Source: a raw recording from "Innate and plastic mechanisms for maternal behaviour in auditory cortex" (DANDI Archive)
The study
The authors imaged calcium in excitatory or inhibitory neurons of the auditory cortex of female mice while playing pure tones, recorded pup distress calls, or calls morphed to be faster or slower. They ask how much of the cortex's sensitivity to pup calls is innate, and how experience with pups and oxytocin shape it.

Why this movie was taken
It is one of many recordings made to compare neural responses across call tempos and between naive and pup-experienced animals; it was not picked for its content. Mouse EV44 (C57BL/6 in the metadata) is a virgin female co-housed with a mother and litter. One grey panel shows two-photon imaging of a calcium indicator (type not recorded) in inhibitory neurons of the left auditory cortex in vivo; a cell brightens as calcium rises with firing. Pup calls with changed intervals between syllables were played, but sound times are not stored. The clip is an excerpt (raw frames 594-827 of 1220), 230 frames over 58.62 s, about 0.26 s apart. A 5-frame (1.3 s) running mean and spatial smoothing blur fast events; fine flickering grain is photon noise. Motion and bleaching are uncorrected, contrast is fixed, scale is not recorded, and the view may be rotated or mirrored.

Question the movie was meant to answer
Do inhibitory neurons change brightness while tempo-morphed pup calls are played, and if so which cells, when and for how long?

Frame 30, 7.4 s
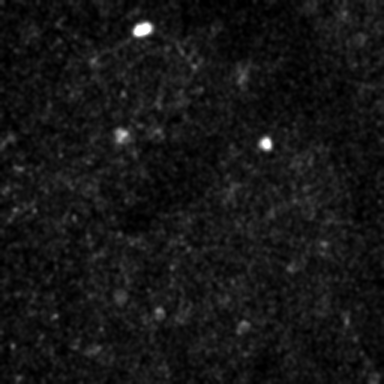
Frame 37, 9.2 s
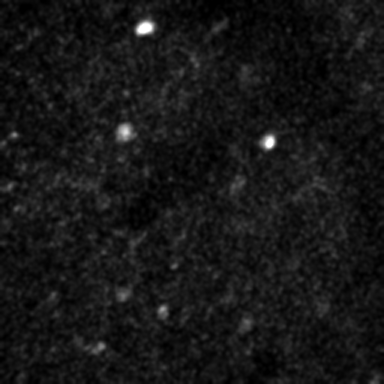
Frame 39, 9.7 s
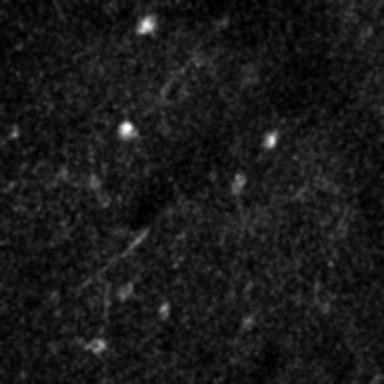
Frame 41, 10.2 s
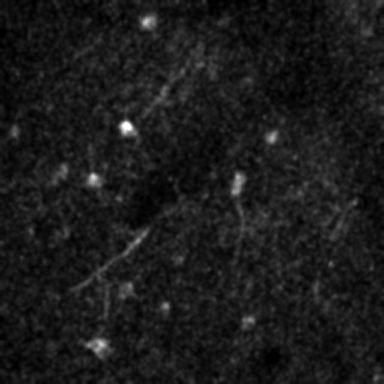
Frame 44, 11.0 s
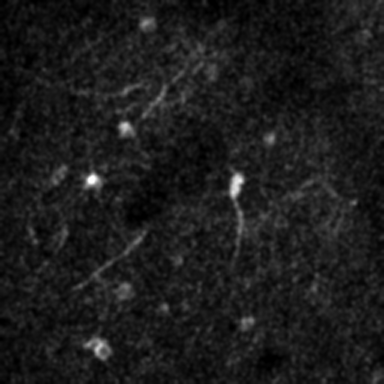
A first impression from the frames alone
The two strongest, longest group episodes each come just before the brain moves. Seen: the topmost soma and its neurites climb after about 5.1 s and the soma is saturated by 6.7-8.2 s; the field starts sliding from about 8.2 s. The topmost saturates again at 53.0-55.5 s with its companions, and sliding resumes from about 55.8 s. Most weaker episodes (about 24, 35, 40, 43 and 51 s) are not closely followed by sliding. Established: arousal and preparation for movement change firing in several cortical interneuron classes, often before visible movement. Inference: this ensemble may carry a pre-movement or arousal signal, or a call may drive both. There are only two pairs, and the 3.1-3.6 s peak, which also lit neurites, has no movement until about 5 s later. An undetected early depth change could also start the brightening.

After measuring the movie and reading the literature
Inhibitory-cell glow often precedes brain movement in one mouse
In one pup-experienced mouse, a group of three inhibitory-cell signals in hearing cortex was brighter than usual before six of seven shifts of the brain under the microscope (clearly so before four), but most strong glows were not followed by a shift and three other mice did not show it, so the cause remains untested.

What is untested comes first: no body, pupil or sound record exists here, so arousal and cause cannot be tested, and brain displacement stands in for movement.

The first reader saw a topmost inhibitory neuron and companions glow strongly twice, each time before the brain slid. The pairing is real: 2 of 2 clear slides in this clip are preceded by it. The ranking is not. For the topmost cell, an equal peak at 3.6 s and a longer episode around 24 s had no slide, and bright frames are clipped. Slow creep also began by about 7 s, shortening the first lead to 1-2 s.

A change of depth is the main optical worry. In the first episode the image became less like the later plane as the cell brightened; in the second it became slightly more like its later plane. Depth is thus unlikely for the first and not excluded for the second. The running mean smears by half a second and cannot by itself create the lead.

Sound times can be inferred: whole-field brightness pulses every 40 raw frames in 4 of 5 pup-call movies. By this clock the second episode falls on a call and the first between calls, so a call might drive one but not obviously the other.

In the same mouse, the three-cell signal was raised before 6 of 7 slides and individually unusual before 4. In the two movies not used to choose the cells it was 4 of 5 and 2 of 5 (p 0.0003 against still periods; it also exceeds periods matched for sound phase). Much speaks against a strong claim. Only 5 of 12 strong group peaks led to a slide. Lowering the movement threshold to 0.8 px removes the effect (7 of 13, p 0.056; held out 3 of 7, p 0.084). One slide had no rise and one was marginal. A bright neighbour showed none (0 of 7), while whole-field brightness rose too. The topmost cell's lagged correlation with displacement speed was not significant in any of three movies. None of 6 usable bouts in three other mice showed it, though with other cells.

My reading, at about 45%, is a shared fluctuation of brain state after which movement is more likely. A call driving both cells and movement is the chief rival (25%). A dedicated motor-preparation signal has no direct support.

The nearest paper opened, PMC13326863, separates spontaneous and sound-evoked movement signals in excitatory auditory cells; PMC10216262 covers inhibitory cells with running and pupil. What would be new is only the seconds-long lead in a few inhibitory cells during pup calls, in one mouse. The source paper could not be opened.

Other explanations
1. A call drives both cells and movement (about 25% as main cause). For: whole-field brightness recurs every 40 raw frames (10.24 s), peaking at phase 3-6, in 4 of 5 pup-call movies (leave-one-out r 0.35, 0.53, 0.53, 0.62; failed in rec_15980577, r -0.18). The second episode peaks near phase 5, so it fits a call by this inferred clock; 3 of 4 bouts in rec_15980592 start at phase 11-18. Against: episode 1 starts at phase 16 and peaks at 23-29; 13 bout starts are not clustered (R 0.28, p about 0.37; a check, includes bouts already under way at clip start); the rise exceeds sound-phase-matched still periods.
2. Depth drift starts the brightening (about 12%). For: sideways creep begins close to the first rise. Against: resemblance to the later moved plane falls 0.44 to 0.00 during 5.1-7.2 s while the soma brightens, rising only after 8 s. In episode 2 resemblance to its own later plane rises slightly, 0.32 to 1.15 (52.5-53.8 s; quiet maximum 0.71), before 8.3 at 57.1 s, so a small shift, or shared activity, is not excluded there. Opposite drift is untested.
3. Chance, selection of threshold and few bouts (about 13%). For: frequent spontaneous peaks, loss at 0.8 px, negative other mice. Against: held-out same-mouse repeat.
4. Dedicated motor-preparation signal (about 5%): no motor measurement; 7 of 12 strong peaks without a bout.

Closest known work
Nearest opened: PMC13326863 (passages). Same: two-photon imaging of auditory cortex, sound-triggered and spontaneous movement separated. Differs: excitatory cells, filmed whisking and twitches; no seconds-long lead found in the passages read.
PMC10216262 (opened, passages): somatostatin inhibitory cells of auditory cortex with running and pupil measured; nearest in cell class; no pre-movement lead in the passages returned.
PMC9905016 (opened, passages): sounds evoke stereotyped small movements that predict visual-cortex activity; supports the call rival; other area.
PMC10499203 (opened, passages): locomotion raises ongoing activity of excitatory auditory cells; no lead found.
PMC6751373 (opened) and PMC8058405 (opened, no match for search words): movement and VIP cells in auditory cortex.
PMC13251989 (not opened; abstract opening) and PMC7318612 (not opened; axial motion artefacts).
Left as new, if it holds: a lead of roughly 1-3 s of a few inhibitory-cell signals over brain displacement during pup-call playback. Passage searches cannot prove it unreported.

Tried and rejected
Brute-force registration gave no output; Fourier registration recovers the visible 10 s slide. Masking the active cells did not remove the early creep. The plane-template test detects both known moved planes (weights 9.7, 8.3). Movement bouts showed no overall call-locking. Whole-field peaks cluster in sound phase (33 peaks, R 0.41, p about 0.004). Shuffles that included moved frames (circular shifts) were set aside as too generous because focus loss dims the cells; only still-frame nulls are used. Threshold scan 0.8-2.5 px run and reported.
Could processing make it? The 5-frame mean smears about 0.5 s each way and cannot make a lead of 1-3 s; display clipping flattens peaks and prevents ranking; single-plane projection leaves depth change open; the 58 s excerpts limit bouts and may favour eventful stretches.

